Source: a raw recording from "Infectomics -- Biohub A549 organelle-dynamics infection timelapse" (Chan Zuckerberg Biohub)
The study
Live A549 human lung adenocarcinoma cells carrying a fluorescent organelle reporter are filmed in 3D on the Mantis label-free and light-sheet microscope, uninfected or infected with Zika or dengue virus (MOI 5), to follow organelles during infection.

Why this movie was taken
It is one of 12 uninfected control fields (wells B1, B4; this is B4, no virus or vehicle added), a baseline for the infected wells. It was not chosen for any event. Top panel: fluorescence, green = SEC61B (endoplasmic reticulum), magenta = mCherry viral infection sensor. From general knowledge, not the record, such sensors are ER-anchored and move into the nucleus when a viral protease cuts them. Bottom panel: label-free phase of the same field, one plane. 50 frames, 30 min apart, from 4 h to 28.5 h after the plate's other wells were infected (taking the archive's time as the first frame); 0.170 µm per pixel. Fluorescence is a projection that may not span the whole cell depth, with gamma 0.7 and fixed contrast; the brightest parts can saturate. Bleaching, drift and focus are uncorrected. Fields of one well may overlap.

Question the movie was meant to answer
Without virus, how do the cells, their ER and the sensor signal look and behave over about a day, and does anything change?

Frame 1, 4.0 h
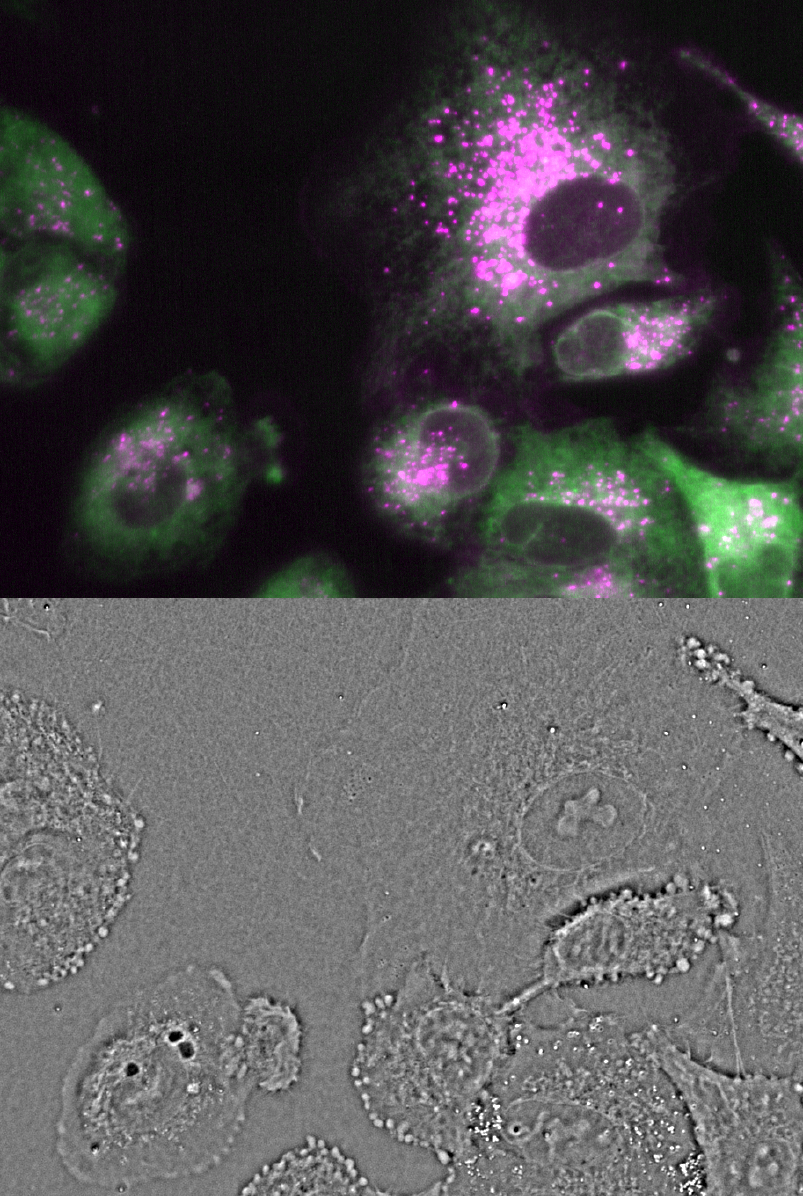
These are A549 lung carcinoma cells, spread as a sparse layer with open substrate between them. SEC61B, a subunit of the translocon that feeds new proteins into the ER, marks an ER membrane continuous with the nuclear envelope. It forms a dense perinuclear mass thinning into a fine network in the large flat cell, and rims around the nuclei of two compact cells. A thin line within one lower nucleus is probably a fold of the envelope.

The mCherry sensor sits in two places. A dimmer pool follows the ER and draws the nuclear rims, as expected of an uncleaved, ER-anchored reporter; in a related design the reporter stays with the ER until a flavivirus protease frees it to enter the nucleus (PMC9640912). The brighter pool is puncta clustered on one side of the nucleus, probably lysosomes or autophagic bodies where acid-resistant mCherry outlasts its degraded carrier; aggregates are another possibility. Nuclei hold only a weak haze, dimmer than their ER rims, and a few spots that may lie above or below them, so nothing suggests cleavage, as expected without virus.

The cells already differ widely in reporter level, size and spreading. The giant cell, with its lobed nucleolus, is very flat, while several others have beaded, bleb-like margins, suggesting retraction or weaker spreading. The coming day tests how much this baseline shifts without infection.

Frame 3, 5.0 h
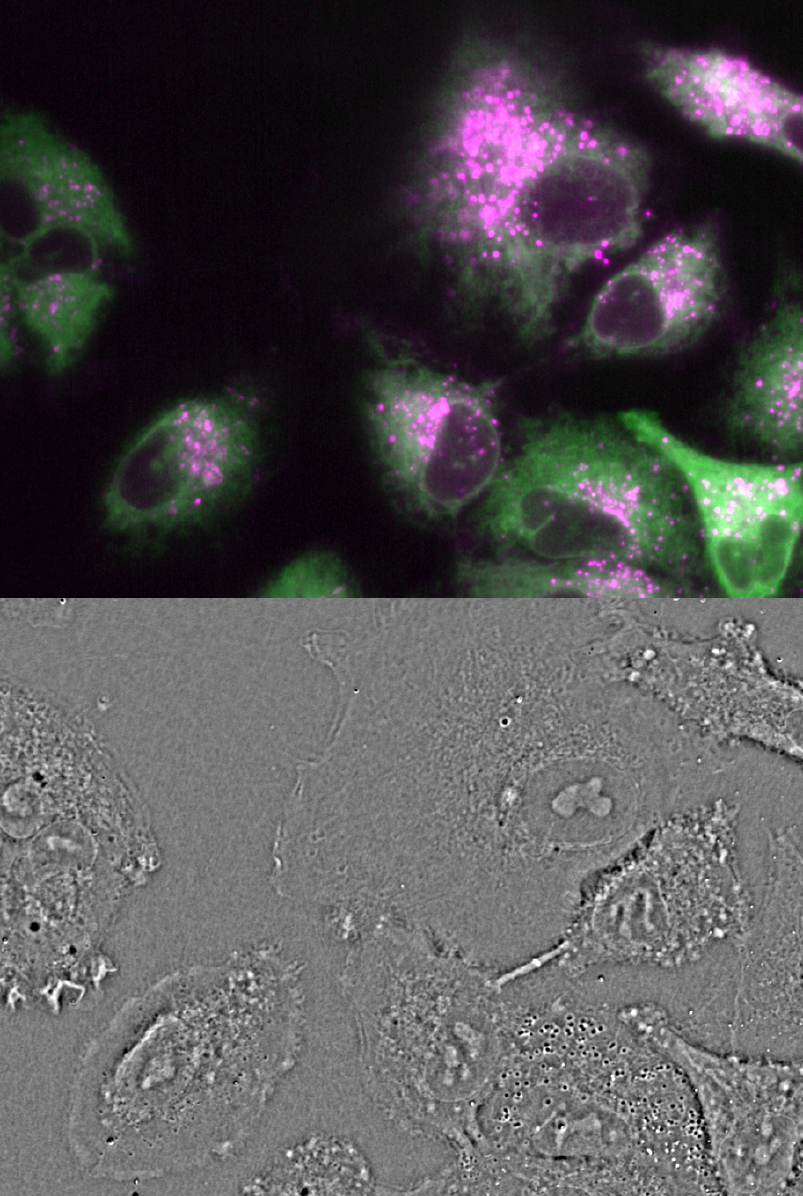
The cells are actively crawling and reshaping, as expected of a sparse, healthy layer. The two compact cells are separating: the upper one moves away from its partner while the straight process joining them lengthens, and the lower one replaces much of its beaded margin with a thin spread edge by 4.5 h. Their sensor puncta sit on opposite, outward-facing sides of their nuclei, so they may be recently divided sisters joined by a late intercellular bridge, though a retraction fibre would look similar. Margins smooth in several cells, making the beading transient, although focus also shifted.

The isolated lower-left cell loses its side ruffle and elongates, while its puncta gather beside the nucleus, as microtubule-based transport could do. The giant cell's far edge now shows ruffles, revealing a lamella well beyond its visible ER.

One lower nucleus keeps its internal line, supporting an envelope fold. No nucleus fills with mCherry, so there is still no sign of cleavage.

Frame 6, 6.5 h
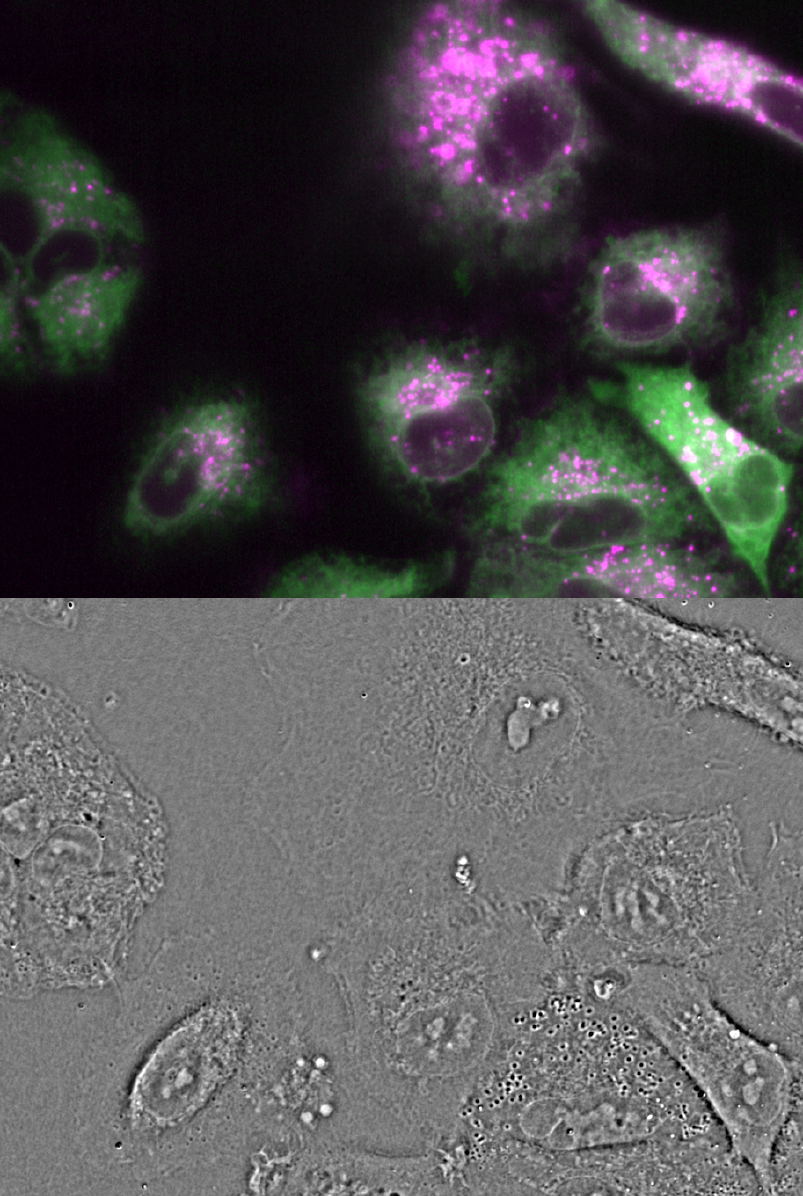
The two compact cells finish separating. The upper cell's link to its neighbour loses its ER thread by 5.5 h and is gone in phase by 6.0 h, when its ER mass is rounder although its outline is still spread; by 6.5 h it has a thin margin all round. Tension in the stretched process followed by recoil would explain this. A scrap with faint SEC61B remains in the gap, possibly torn-off process, and nothing settles bridge versus retraction fibre.

The giant cell's nucleus travels about 16 µm away from them and turns, carrying its lobed nucleolus around, so actomyosin or microtubule motors are probably repositioning it as the cell migrates. The bright triangular cell moves tip-first: ER-filled blebs at its tip at 6.0 h give way to a flatter front as the body narrows into a spindle.

The lower nucleus's line now separates a small lobe from a large one, strengthening the envelope-fold reading. mCherry over the upper compact nucleus brightens at 5.5 h, then fades, more like overlying puncta and sensor-bearing ER than cleavage.

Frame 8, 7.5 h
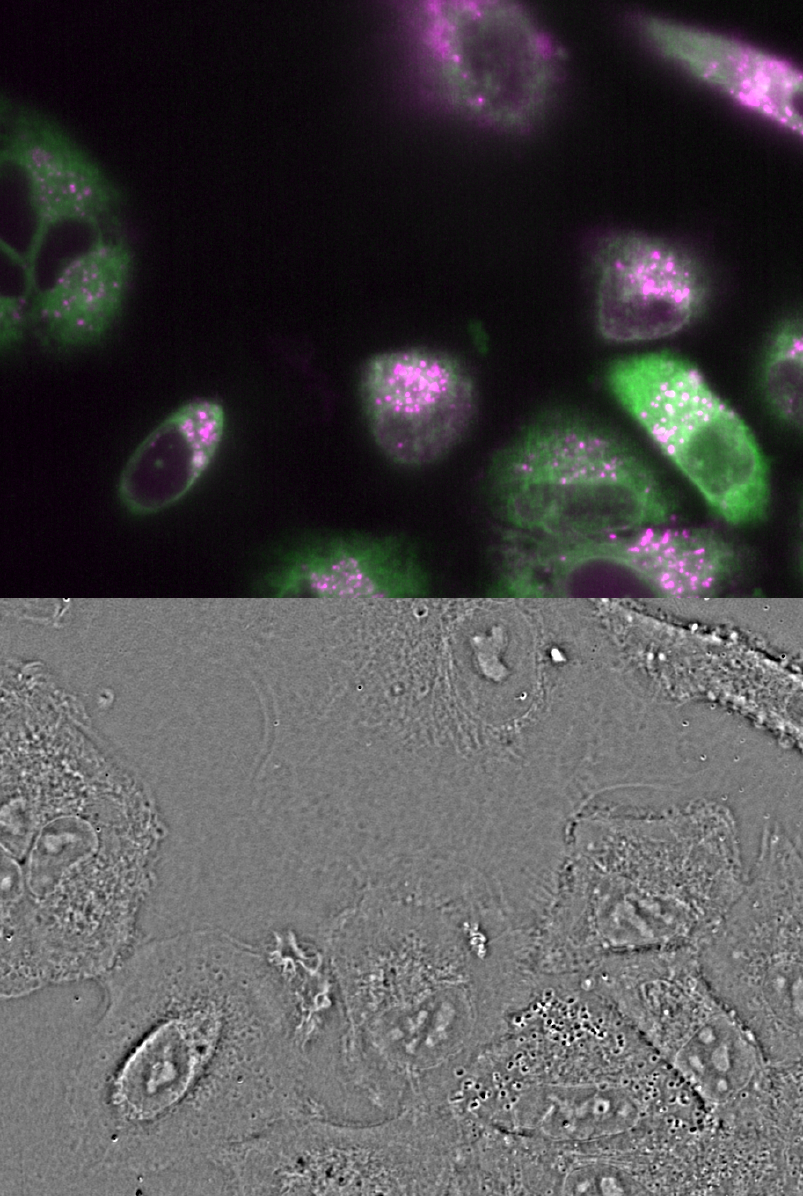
The cells keep migrating while the fluorescence plane has probably moved upward. From 7.0 h, ER appears to shrink around most nuclei and SEC61B and puncta lie across several of them, yet phase shows the cells still spread, so this is neither ER collapse nor nuclear sensor entry. The lower-left nucleus stays cleanly rimmed and nearly free of mCherry, fitting a taller cell without cleavage.

The bright spindle cell retracts its pointed rear by 7.0 h and advances with a blunt front toward the upper compact cell, as actomyosin contraction with release of rear adhesions could produce. That neighbour spreads into an angular shape behind a thin lamella. The giant cell's nucleus travels roughly another 12 µm away from them.

The lower-left cell has a broad lamella around its compact body; by 7.5 h a strong ruffle stands between it and the lower compact cell, probably renewed actin-driven protrusion. At the left, three nuclei lie packed together with dark seams between them in phase, so they probably belong to closely apposed neighbours rather than to one multinucleate cell.

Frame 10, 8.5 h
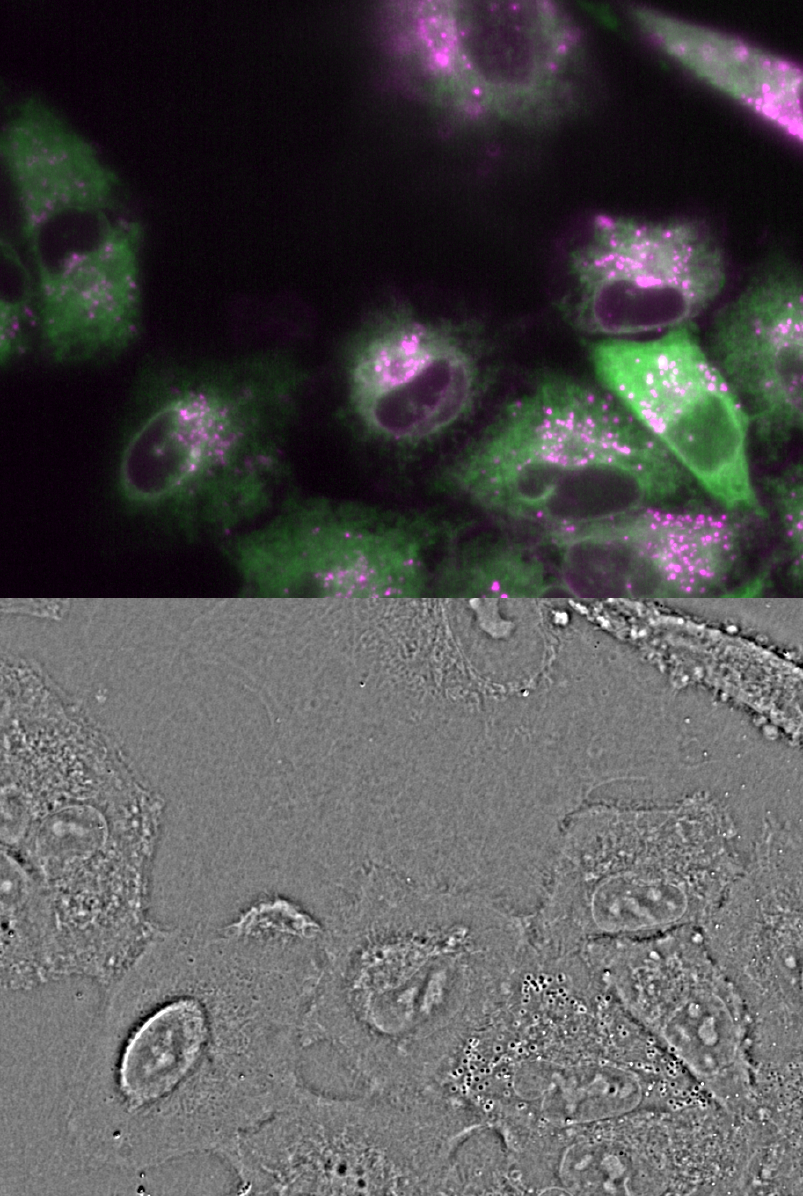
The cells keep their polarity as they migrate, and the focal plane has probably returned to a lower level. SEC61B now fills spread cytoplasm again and nuclei appear as clear, ER-rimmed voids, supporting the earlier view that the ER never collapsed and the sensor never entered nuclei.

The bright spindle cell draws its rear into a narrow tail as its broad front presses close to the upper compact cell. That neighbour's nucleus lies flattened beside the contact, while its puncta and lamella face open substrate, as a cell polarising away from contact might do. The lower compact cell's nucleus becomes bean-shaped, its hollow facing the puncta, perhaps indented by a centrosome-Golgi region.

The lower-left cell's ruffle vanishes by 8.0 h, and a compact arc appears at its upper edge by 8.5 h, consistent with short-lived actin protrusion. The folded nucleus now shows a curved SEC61B inlet, strengthening the envelope-invagination reading. The left-hand nuclei each carry their own ER rim with seams between them, as separate neighbouring cells would.

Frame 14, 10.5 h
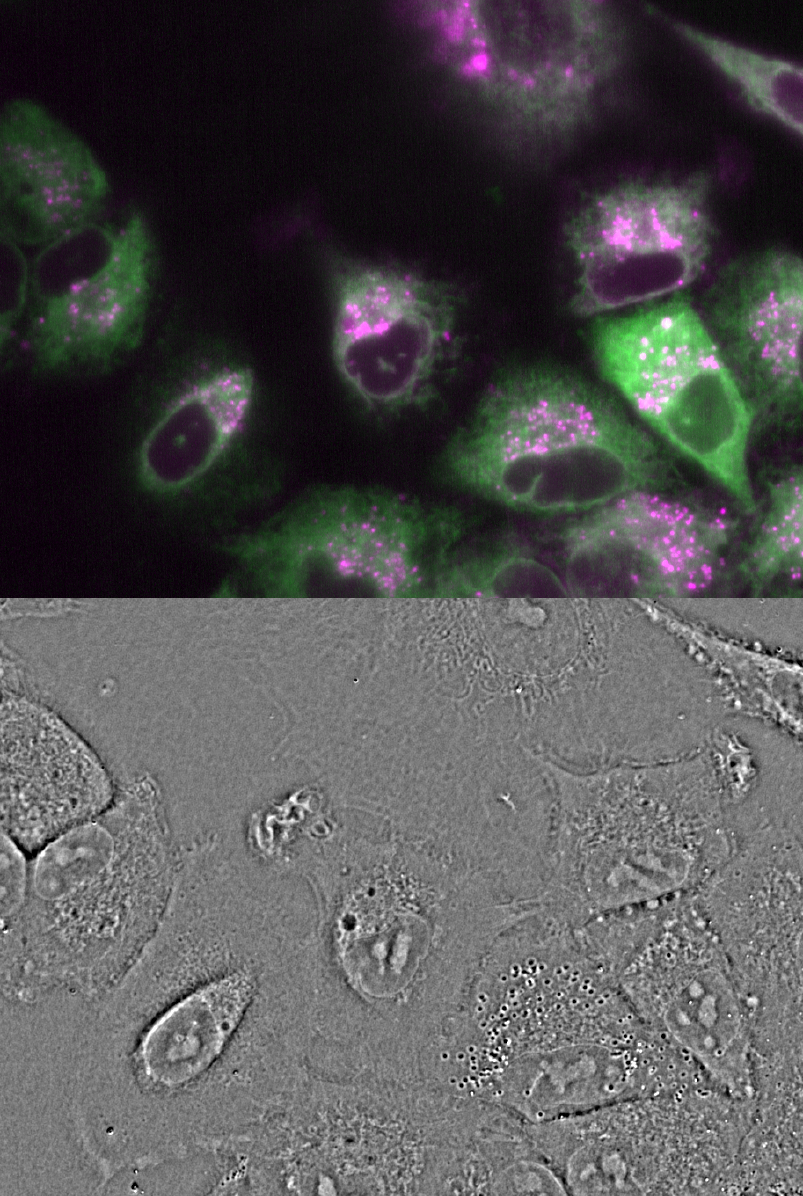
The cells whose fronts have met now largely stop advancing while free edges keep protruding, as contact inhibition of locomotion would produce. The bright spindle cell barely moves against the upper compact cell, which keeps its lamella on the open side and ruffles at a corner by 10.5 h. This ruffle, like the new one above the lower-left cell, carries faint mCherry with little SEC61B, perhaps a small non-ER pool in folded, thick cytoplasm.

The lower compact cell's nucleus deepens from bean to horseshoe by 9.0 h and appears bilobed at 10.0 h, then fills out by 10.5 h with short SEC61B lines inside. Puncta sit in the hollow, supporting indentation by a centrosome-Golgi region. The folded nucleus keeps its inlet throughout.

The lower-left cell gathers ER and puncta into a teardrop-shaped body while its lamella stays spread. Among the left-hand cells, one contracts and thickens between 10.0 and 10.5 h, drawing a sharp dark border against its neighbours. Early mitotic rounding is possible but unproven. Nuclei still show no sensor accumulation.

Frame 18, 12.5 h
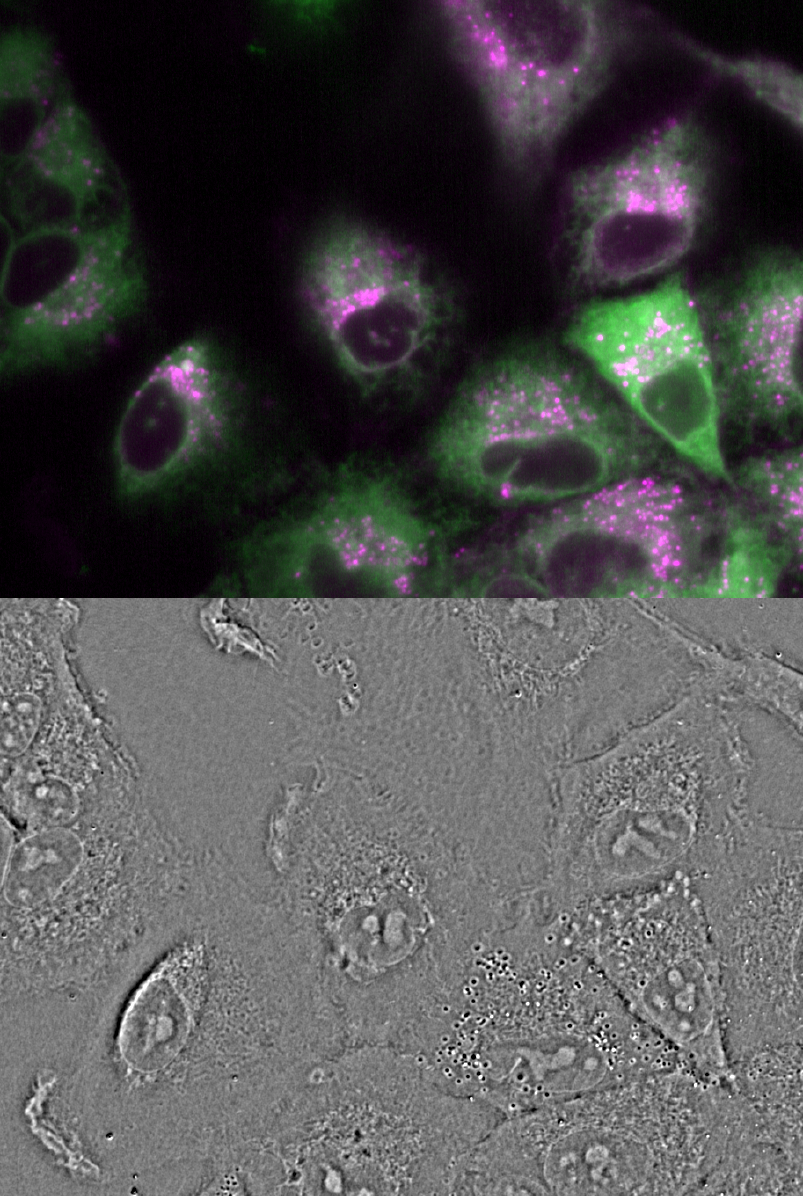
One left-hand cell has divided, settling the earlier question in favour of mitotic rounding. It is a sphere at 11.0 h, two bodies occupy its place by 11.5 h, and by 12.5 h these have flattened around two small, ER-rimmed nuclei with nucleoli. Metaphase and cleavage fell between frames. Cortical tension rounds dividing cells; the daughters then re-form envelopes from ER membrane and readhere. Their nuclei stay dark in mCherry, although mitosis opens the nucleus to cytoplasm, so there is probably little freely diffusing, nuclear-targeted sensor.

The upper compact cell's nucleus shifts about 7 µm away from the spindle cell, after allowing for a shared shift of the field, and becomes less flattened. The spindle cell follows, its nucleus moving about 5 µm the same way, so the two stay pressed together and their nuclei separate by only 2–3 µm. The leading cell may be repolarising after contact inhibition, but the contact is not yet released.

The folded nucleus keeps its inlet, showing a stable envelope fold. Its cytoplasm remains packed with dense granules, probably lipid droplets, with no matching SEC61B or mCherry pattern. Another cell's ruffled edge enters the upper gap by 12.5 h.

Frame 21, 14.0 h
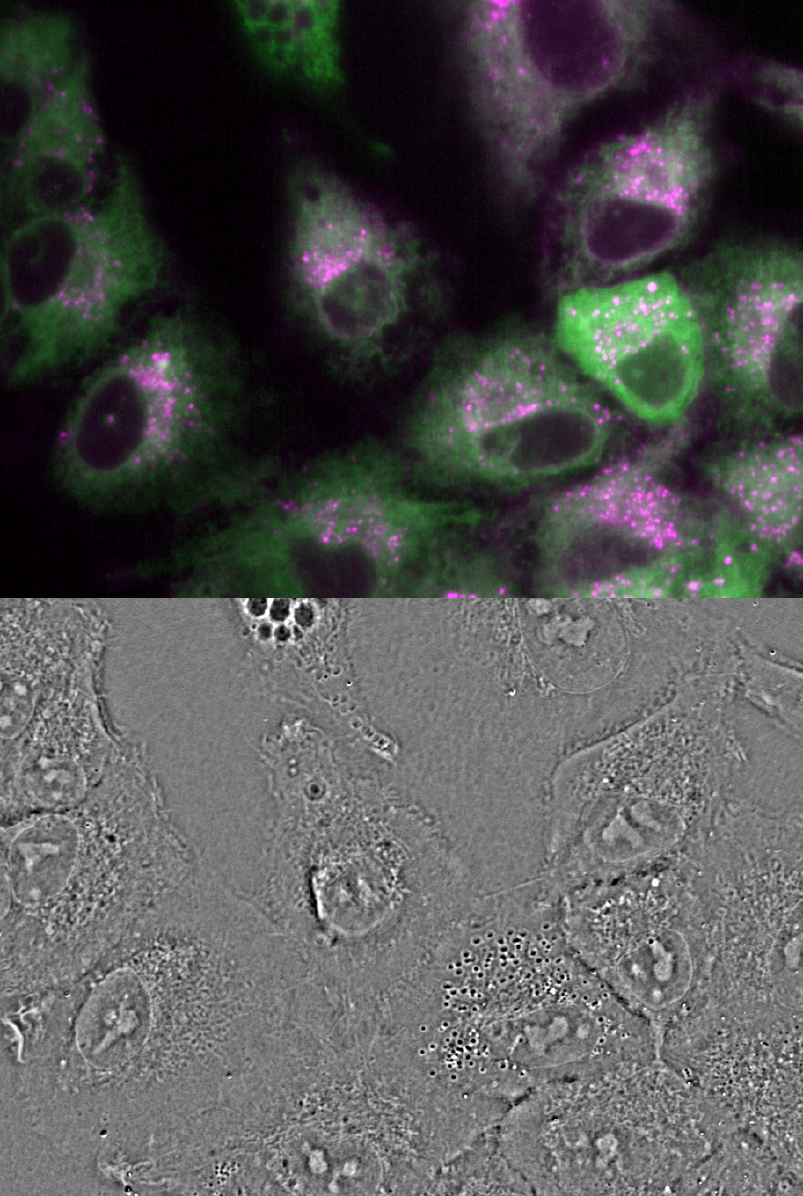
The bright spindle cell gives up its polarised shape while its front stays beside the upper compact cell. Its ER-filled tail withdraws by 13.0 h and its rear rounds up around the nucleus. By 13.5 h phase shows a thin stalk still tethering the rear, so actomyosin probably pulled the cytoplasm in faster than the last adhesions let go.

The lower-left cell flattens from its teardrop and shifts its nucleus roughly 5 µm outward, its puncta fanning along the trailing side. The lower compact cell moves its ruffle to the tip and extends toward the upper gap. Its nuclear inlet gives way to ER strands across the nucleus, probably overlying or infolded ER; the rim persists, so this is not mitosis. A round SEC61B-free hole matching a phase vesicle near its front could be a macropinosome.

A cell entering the gap has ER squeezed between large round inclusions, vacuoles or big lipid droplets, showing that such remodelling can occur without virus. Nuclei still show no sensor accumulation.

